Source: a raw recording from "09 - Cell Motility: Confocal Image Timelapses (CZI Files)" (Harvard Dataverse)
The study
A cell-motility collection of live cells in hydrogels (3D culture inferred) under three conditions, Control, Stiff and CondMed (inferred: untreated, stiffened gel, conditioned medium), with three gels per condition and three fields per gel, in four imaging sessions. Species, cell type and gel composition are not stated.

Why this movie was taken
It is one routine field, Control gel 3, field 2, recorded for cell tracking. Confocal, 10x/0.30; one 639 µm field in two panels, 1.07 µm/pixel. Left (grey): constitutive red reporter, maximum projection of 27 planes (nominal step 5.67 µm), so movement in depth is not resolved. Right: the same signal in red over middle-plane brightfield, which the authors used to track gel drift. Nine frames, 1 h apart, over 8 h, labelled hours 37-45 (file clocks suggest about 2 h later); what hour 0 marks is unknown. Drift is uncorrected: motion shared by the whole field is gel or stage drift, and cells can brighten or fade by crossing the imaged depth. Contrast is fixed per movie and the brightest parts saturate. Brightfield also shows objects outside that depth; any large round outlines are unidentified.

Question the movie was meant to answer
Do the cells change position or shape in a control hydrogel over these hours, beyond motion shared by the whole field?

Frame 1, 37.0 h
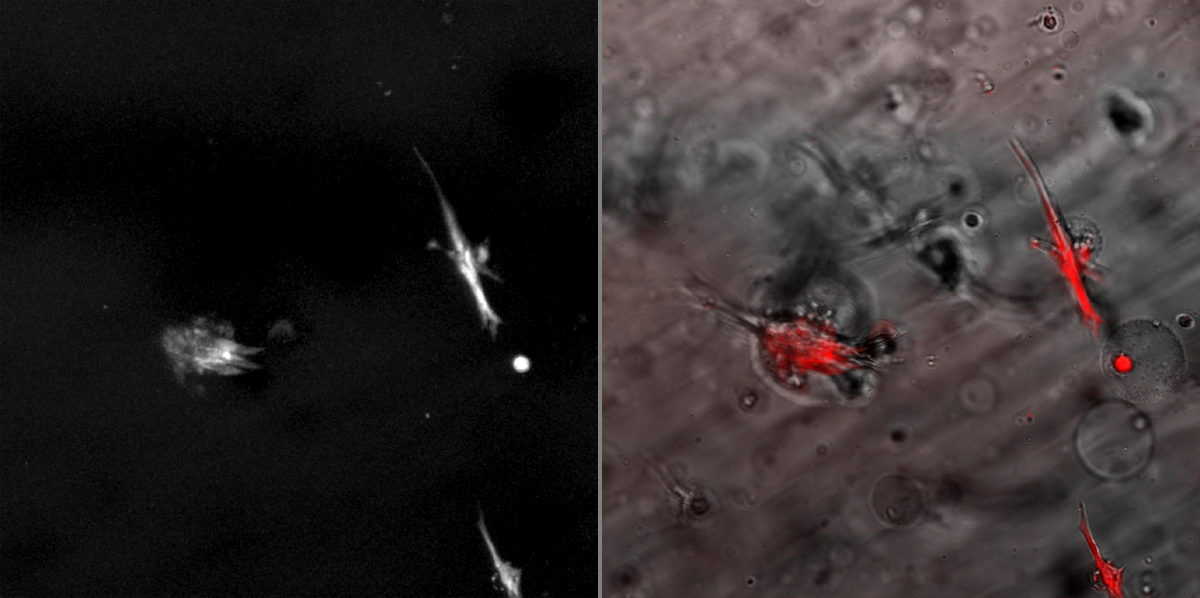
These are living cells embedded in a soft hydrogel, each filled with a constitutive red reporter that shows where the cell body and its extensions lie but not how active its motility machinery is. In other 3D matrices, elongated cells move by pushing out actin-based protrusions, gripping the matrix through integrins and pulling with myosin, often while proteases or cell forces open a path. The movie asks whether cells in this control gel extend, retract or travel over eight hours, beyond any drift the whole field shares.

At the start, several cells are already polarised. One spindle cell spans roughly 200 µm, with a long tapering process at one end, a short forked tip at the other and side branches at mid-body, so it has evidently been spreading into the gel; which end leads cannot yet be told. A second spindle is cut off by the field edge. A broader, ragged body with streaky signal and finger-like projections, pressed against a round outline, may be one spread cell or a small cluster. A compact, bright round body near the first spindle shows no processes and could be an unspread, dividing or dying cell. Faint elongated shapes without signal are probably cells outside the imaged depth or lacking reporter.

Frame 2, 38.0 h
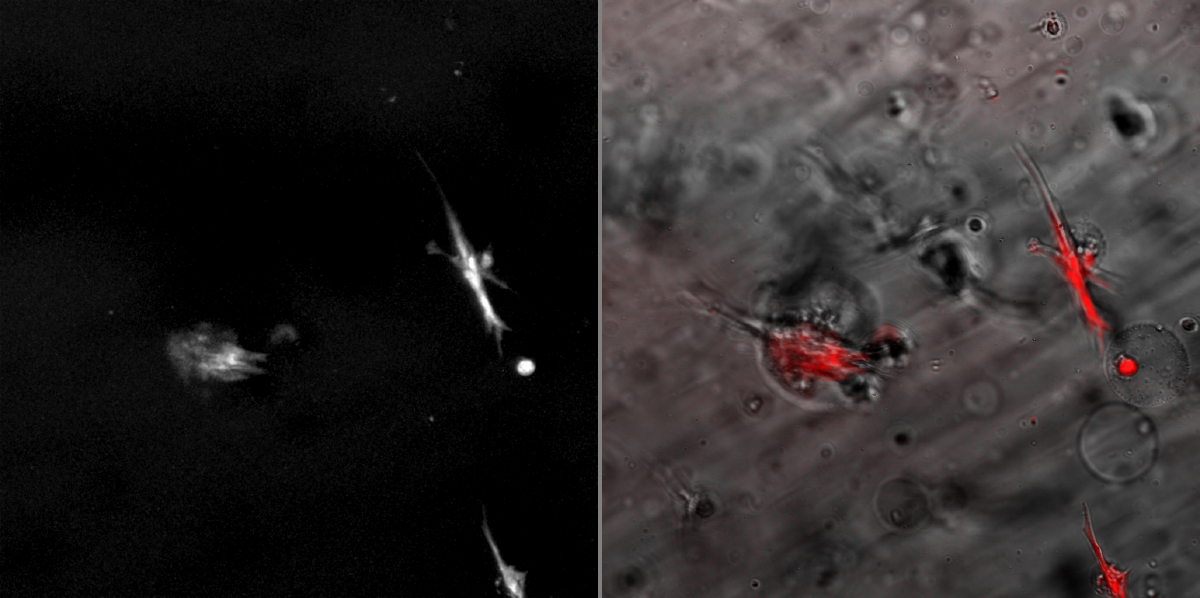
The first spindle cell is extending while its long process stays in place, which fits protrusion and matrix probing before the body moves. Nearly everything in the field shifts together by about 6 µm, which is gel or stage drift. Beyond that, the cell's forked end has sent a thin prong roughly 10-20 µm further toward the round body. A side branch at mid-body has lengthened by perhaps 10 µm, while the opposite one has become a thinner stalk with a knobbed end. Actin-driven growth into the gel probably underlies these changes, though a process tilting into view could add apparent length.

The tip of the long process has not pulled back, but its reporter is fainter, so cytoplasm may be draining toward the body, or the process may have shifted in depth. That hints that the forked end leads. The ragged body and cut-off spindle move only with the drift. The round body remains rounded and undivided, so its state is still unresolved.

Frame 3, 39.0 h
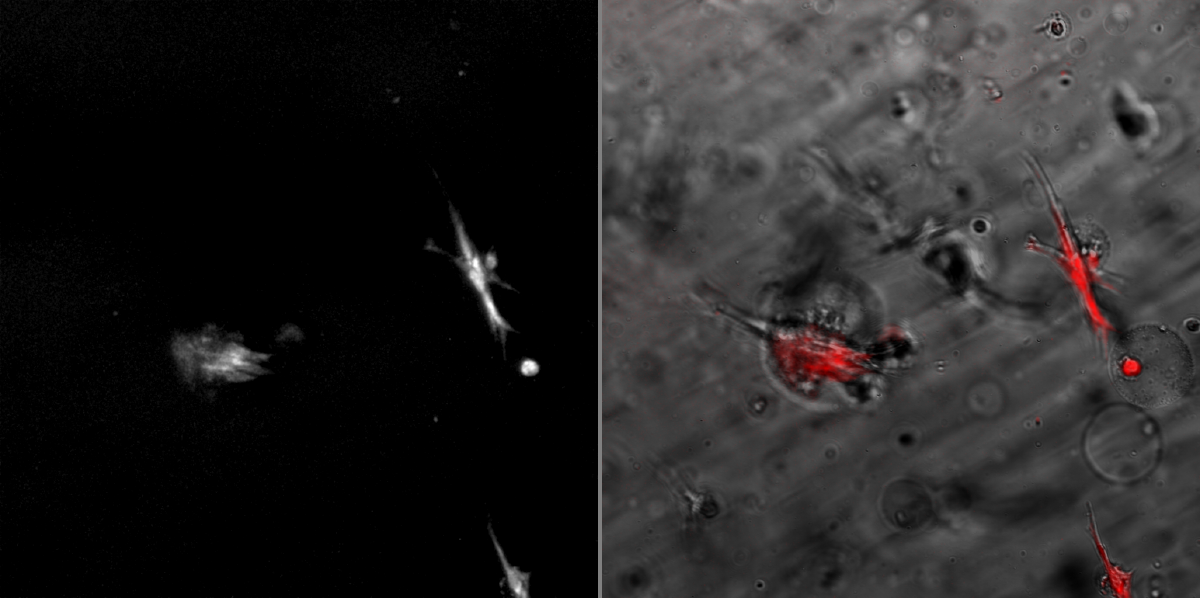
The first spindle cell is beginning to withdraw the end of its long process, while its body has shifted by at most about 3 µm since the start, close to what drift correction can resolve. After subtracting the shared drift of about 4-5 µm, the tip has moved roughly 10 µm toward the body in both reporter and brightfield, and the last stretch has dimmed to a faint thread. Weakening adhesions at this end and myosin-driven shortening would explain that, although a tilt out of depth could add to it and every object in the field, the round body included, is now dimmer.

This supports the forked end as the front only weakly: its prongs have held, advancing at most a few micrometres, so last hour's extension has slowed. The knobbed side branch has instead stretched about 6 µm further out, so the cell is still probing sideways.

The ragged body's two fingers stay where they were to within a micrometre or so, which gives no sign of local protrusion. The round body and cut-off spindle only drift.

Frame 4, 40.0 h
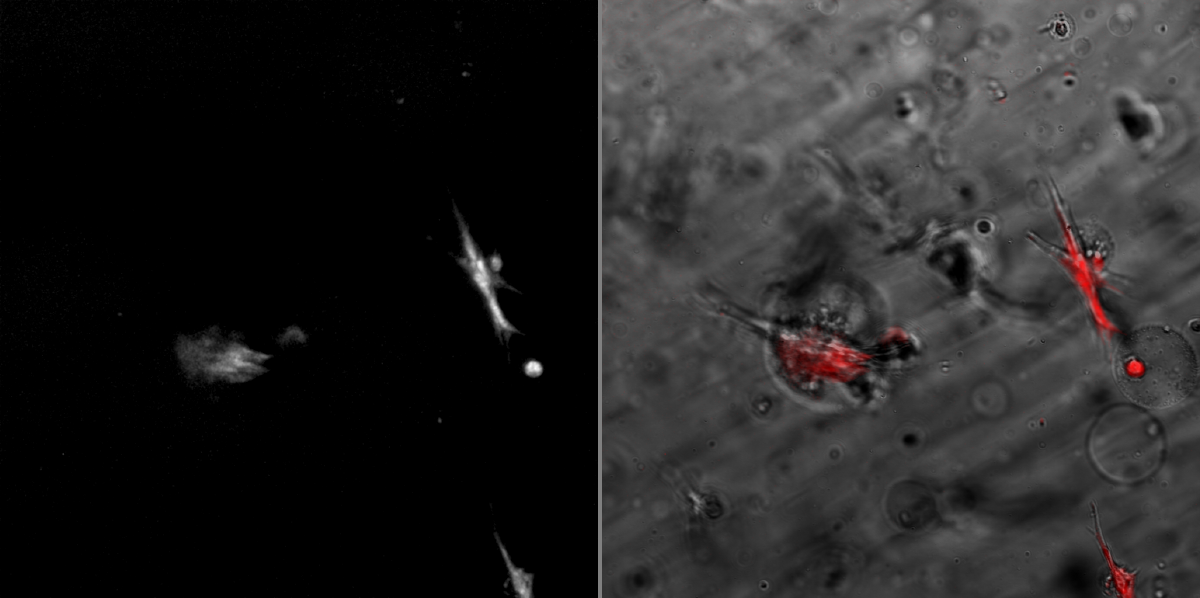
The first spindle cell is withdrawing strongly at the end opposite its fork. With the shared drift of about 4 µm subtracted, the long process has shortened by roughly 30 µm in both reporter and brightfield, about three times last hour's loss. The agreement makes true retraction more likely than a tilt, probably myosin-driven shortening as distal adhesions let go.

The knobbed side branch has emptied too: only a stump and a faint speck at the old tip carry reporter, while brightfield still shows a thin strand between them. Cytoplasm has probably flowed back to the body, leaving something like a retraction fibre; a depth change is less likely because the strand remains visible in the middle plane.

The forked end holds without extending its prongs, but the body now lies some 4-6 µm nearer that end than at the start. The cell is therefore mainly shortening, with a first hint of a slow body advance.

On the cut-off spindle, a fine spike about 15 µm long now stands out in brightfield where the shaft had a web-like corner and then a short stub. It carries no visible reporter, so it may be a thin new process or a strand left as the web drew in. The ragged body's fingers do not extend, and the round body only drifts.

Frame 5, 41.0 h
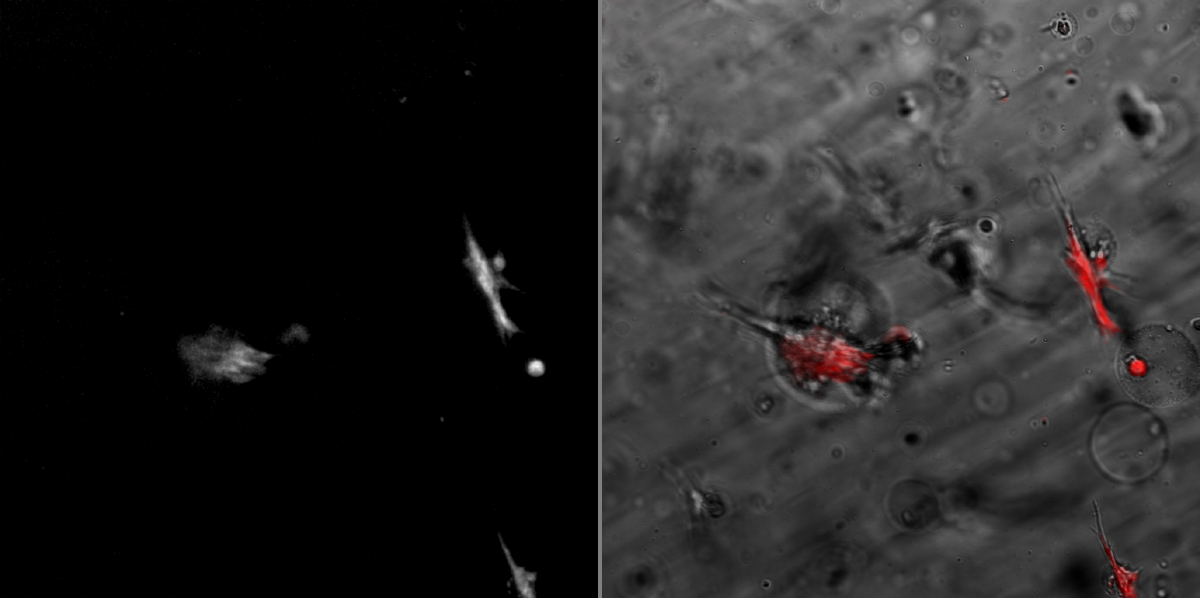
The first spindle cell is drawing its cytoplasm further back from the end opposite the fork without shortening that process as a whole. Beyond the shared drift of 2-3 µm, the reporter tip has receded by up to another 30 µm, yet two parallel brightfield edges still reach the place where the process ended an hour ago, some 40 µm beyond the reporter. Withdrawal has thus changed from shortening in both channels to emptying inside a standing outline. The edges may be a thinned process or an empty track left in the gel, and brightfield cannot say which.

The knobbed branch's outer strand has disappeared, leaving a stub. This fits a retraction fibre that let go and recoiled, though it may have left the middle plane.

At the fork, the main tip holds while the thin prong has been withdrawn by roughly 15 µm. Its outline has gone from brightfield as well, so this is more than dimming, and it weakens the case for that prong as a stable front. The body nevertheless lies 5-9 µm nearer the fork than at the start, beyond the gel's own scatter of 1-2 µm, so the cell is becoming compact while creeping that way.

The cut-off spindle's thin tip has also lost reporter while its outline stays, and every object in the field is dimmer, so dimming may exaggerate the reporter losses. The spindle's new spike persists. The ragged and round bodies only drift.

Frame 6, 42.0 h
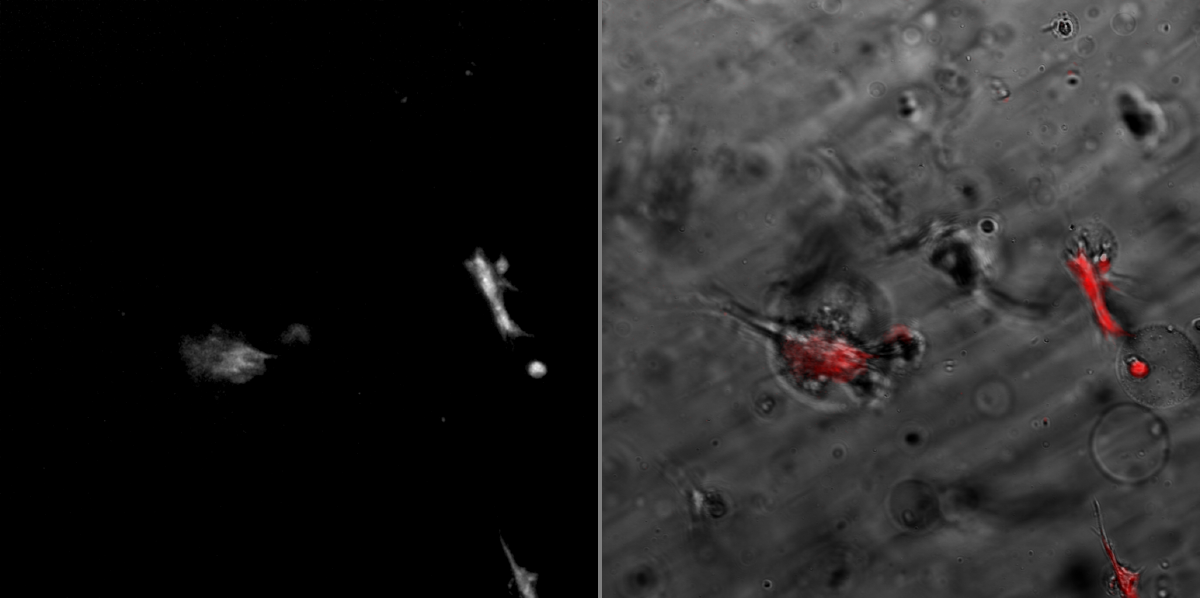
The first spindle cell has now pulled in the rest of its long process, the largest shape change so far. Drift is only about 1-2 µm, yet the reporter tip has receded about 35-40 µm and the end is blunt and two-lobed. The two brightfield edges are gone too, apart from a faint short streak. Last hour's outline was therefore probably a thinned process still attached to the gel, rather than an empty track, although an elastic gel could have closed over a track. Release of the distal adhesions followed by myosin-driven shortening and recoil of the process would explain the speed, and in other 3D matrices rear retraction depends on RhoA and actomyosin (PMC6863396). Marks in the nearby gel shift by less than about 1 µm, so no release of pull on the gel is resolved here.

The cell is now roughly 105 µm long, about half its starting length. Protrusion at the opposite end starts within the same hour: the fork's outer prong lengthens by about 10 µm, although the field is slightly dimmer than before. The body has crept about 3 µm further and now lies 8-12 µm nearer the fork than at the start, so rear-type retraction is accompanied by slow forward travel. The side branch has shortened slightly.

The cut-off spindle keeps most of its tip, so general dimming cannot explain the loss. The lower finger of the ragged body has become blunter, a change of a few micrometres at most that depth could explain. The round body only drifts.

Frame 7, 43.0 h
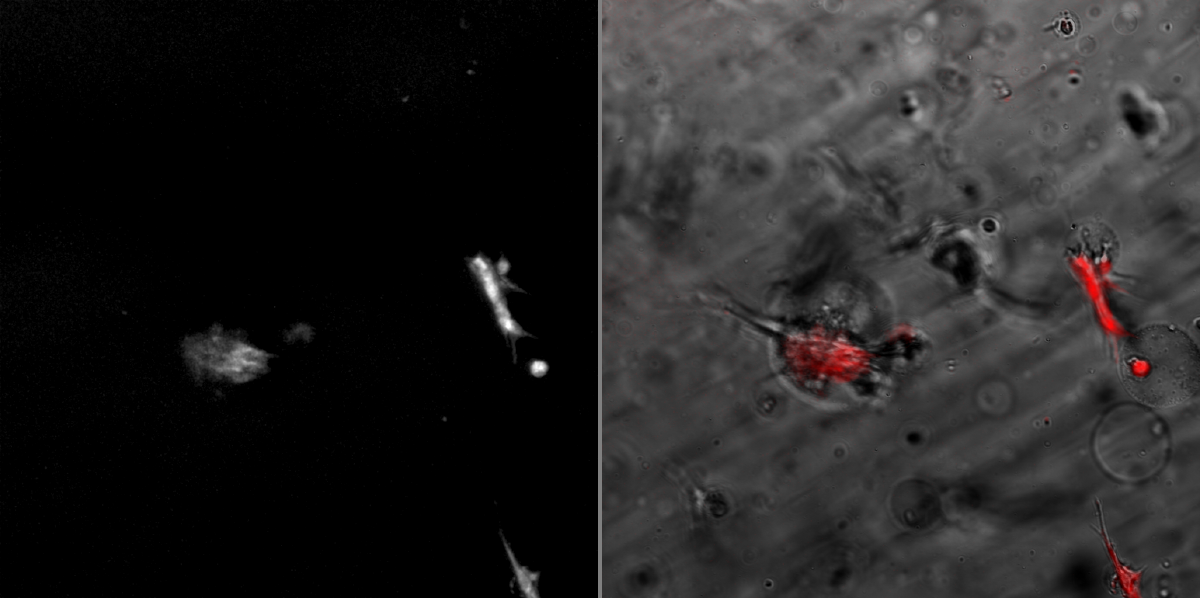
The first spindle cell is now mainly protruding, as its tail-end retraction nearly stops. With drift only about 1-2 µm, its forked end has regrown a thin prong roughly 15 µm beyond last hour's outline, beside the round body and along the edge of the large round outline. The prong runs where the one withdrawn by 41 h had been. Its outline returns in brightfield as well, so the field's recovering reporter brightness cannot explain it. Actin-driven probing into the gel probably rebuilt it, perhaps along a path or adhesions left by the first prong. A faint trace was perhaps already present last hour.

The mid-body side branch has also lengthened by about 5 µm, while the opposite, blunt end has come in by only about 5 µm, its lobes reshaped. Fibroblasts are known to alternate transient front protrusions with abrupt retractions of a narrow tail (PMC10881163), and the sequence here resembles that, strengthening the case for the fork leading. The body supports this: it lies 10-14 µm nearer the fork than at the start, a slow creep of under 2 µm per hour that began before the tail let go.

The ragged body's streaks stand out more without clear outward growth. The round body and cut-off spindle essentially only drift.

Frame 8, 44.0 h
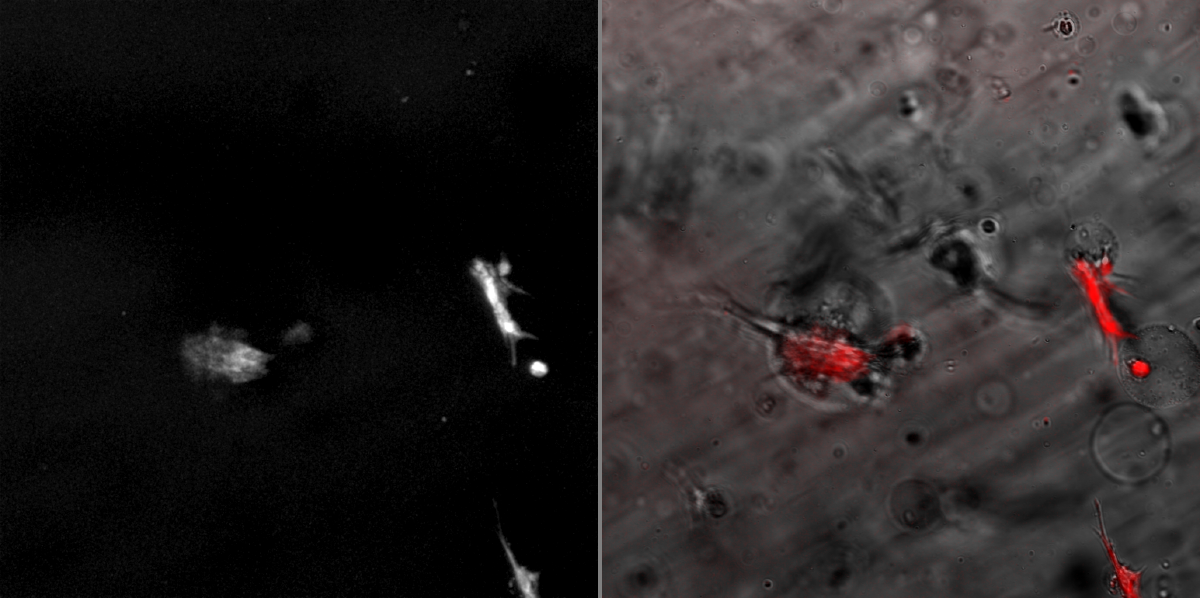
The first spindle cell is keeping its regrown protrusion at the fork while its blunt end draws in slightly further, which fits a front that holds the gel as the rear shortens. With almost no shared drift, the thin prong beside the round body persists in both channels and may be up to about 5 µm longer. The neighbouring prong has grown by about 4 µm, and the blunt end has receded by roughly 4 µm. Last hour's protrusion has therefore outlasted one interval, probably because adhesions hold it, but growth has slowed. The body's own advance this hour is 2 µm or less, too little to separate from error, although it remains about 12-14 µm nearer the fork than at the start.

The cut-off spindle's thin process carries reporter almost to its tip again, about 25 µm further than before, although its brightfield outline was already there. Returning cytoplasm could do this, but the whole field has brightened and a small depth shift is also possible, so this is not evidence of new growth. The ragged body and round body show no convincing shape change or travel.

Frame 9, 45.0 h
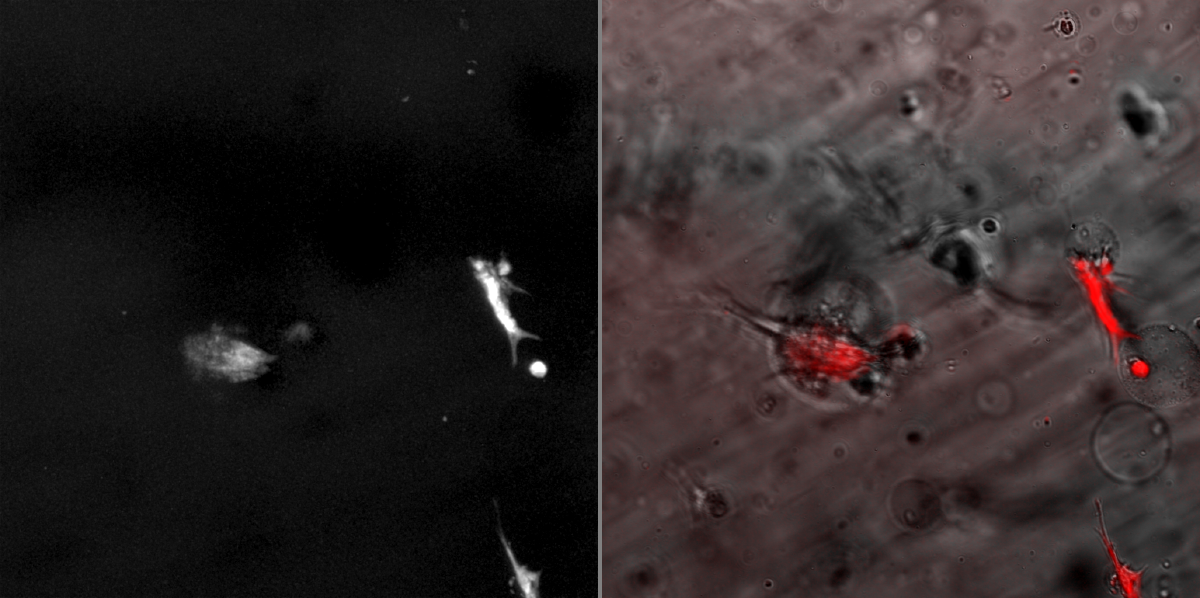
The first spindle cell is consolidating its fork rather than extending it, while neither end has moved convincingly. Shared drift is negligible, and the thin prong's tip stays where it was beside the round body, weakening last hour's hint of growth. The prong's base has changed: two thin processes that left the body separately now rise from a smoother, tapered Y, and both look thicker. The thin prong's outline is also stronger in brightfield, so cytoplasm has probably flowed into a stabilised protrusion, although a small tilt and the brighter field could exaggerate this. The neighbouring prong has gained perhaps 3 µm, while the blunt end's retraction has stopped; one corner sits a few micrometres further out, too little to call protrusion.

The ragged body shows a slightly sharper point but no clear travel; the cut-off spindle and round body hold, and the latter never spread or divided.

So over eight hours one cell reshaped markedly: it nearly halved its length, rebuilt its fork and shifted its body some 11-13 µm toward that fork, while the round body and surrounding gel kept together within 1-2 µm. A gradual tilt in depth could contribute. Adhesion turnover and contractility probably drove this, but neither was measured.

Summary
These reporter-filled cells sit in a soft hydrogel, where shape reflects a balance between protrusion, grip on the gel and contraction. One spindle cell, about 220 µm long at 37 h, does most of the visible reshaping. It probes with a thin fork prong at 38-40 h and with side branches, one of which empties and disappears by 41 h. From 39 h its long process withdraws: it shortens by about 30 µm in both channels at 40 h, empties of reporter at 41 h while the remaining brightfield outline stands, then comes in to a blunt end by 42 h. In total that end comes in by roughly 120 µm. The thin prong is withdrawn at 41 h. Within the hour of the final recoil the fork's other prong lengthens by about 10 µm, and at 43 h the thin prong regrows where it had been, persists at 44 h and is thicker at its base by 45 h. Meanwhile the body creeps about 12 µm toward the fork. The cell finishes about 120 µm long, prong included. In other systems, adhesion release and RhoA-driven actomyosin contraction drive rear retraction (PMC6863396) and actin drives protrusion; probably they do here. The cut-off spindle gains one fine spike at 40 h, the ragged body changes little, and the round body stays round. Shared drift slows from about 6 µm per hour to almost none.

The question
Yes, for one cell. Shape clearly changes beyond shared drift: 37, 40, 41 and 42 h show its long process present, shortened, emptied and gone, and 41-43 h show the thin prong absent and then regrown, in brightfield as well as reporter. The field dims until 42 h and recovers by 45 h, as other control fields do, so dimming cannot explain either change. Position changes slowly: the body's internal texture, a reporter-bearing knob beside it and the base of the fork all shift 11-13 µm toward the fork by 45 h, about 1.5 µm per hour, while the round body and nearby gel agree within 1-2 µm. A gradual tilt in depth could contribute. Whole-cell centroids would overstate this travel, because losing the tail alone moves the reporter's centre toward the fork. The ragged body's separate fingers at 37 h become one blunter point by 45 h, a smaller change that depth could explain, and neither it nor the cut-off spindle clearly travels. Few cells, one field and unresolved depth prevent generalising to this gel.

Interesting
First, the spindle's withdrawal stops beside a granular round object, and its regrown prong follows the edge of another; the ragged body also abuts a round outline. Such objects might offer grip or a path along their surface, and regrowth in the same place would fit a path or adhesions left by the first prong. Confidence is low, since projection can fake contact. Full 3D imaging with an adhesion marker, and counts against random placement, would test it.

Second, the long process loses reporter before its outline vanishes, and faster protrusion begins in the same hour as the final recoil. Tail release may free tension or membrane for the front. However, the body was already creeping forward before release, so release cannot have started that movement. The order is fairly secure at hourly resolution, but causation rests on one event. Cutting a process by laser, or inhibiting myosin, with minute-scale imaging, would test it.

Third, the bright round body keeps its shape for eight hours, too long for typical mitosis; another field of the same control gel has a similar body that also stays round. It may be dead, unspread or confined by the round outline overlapping it. Unusual arrest is possible. A viability dye, a nuclear marker and depth-resolved imaging would distinguish these.

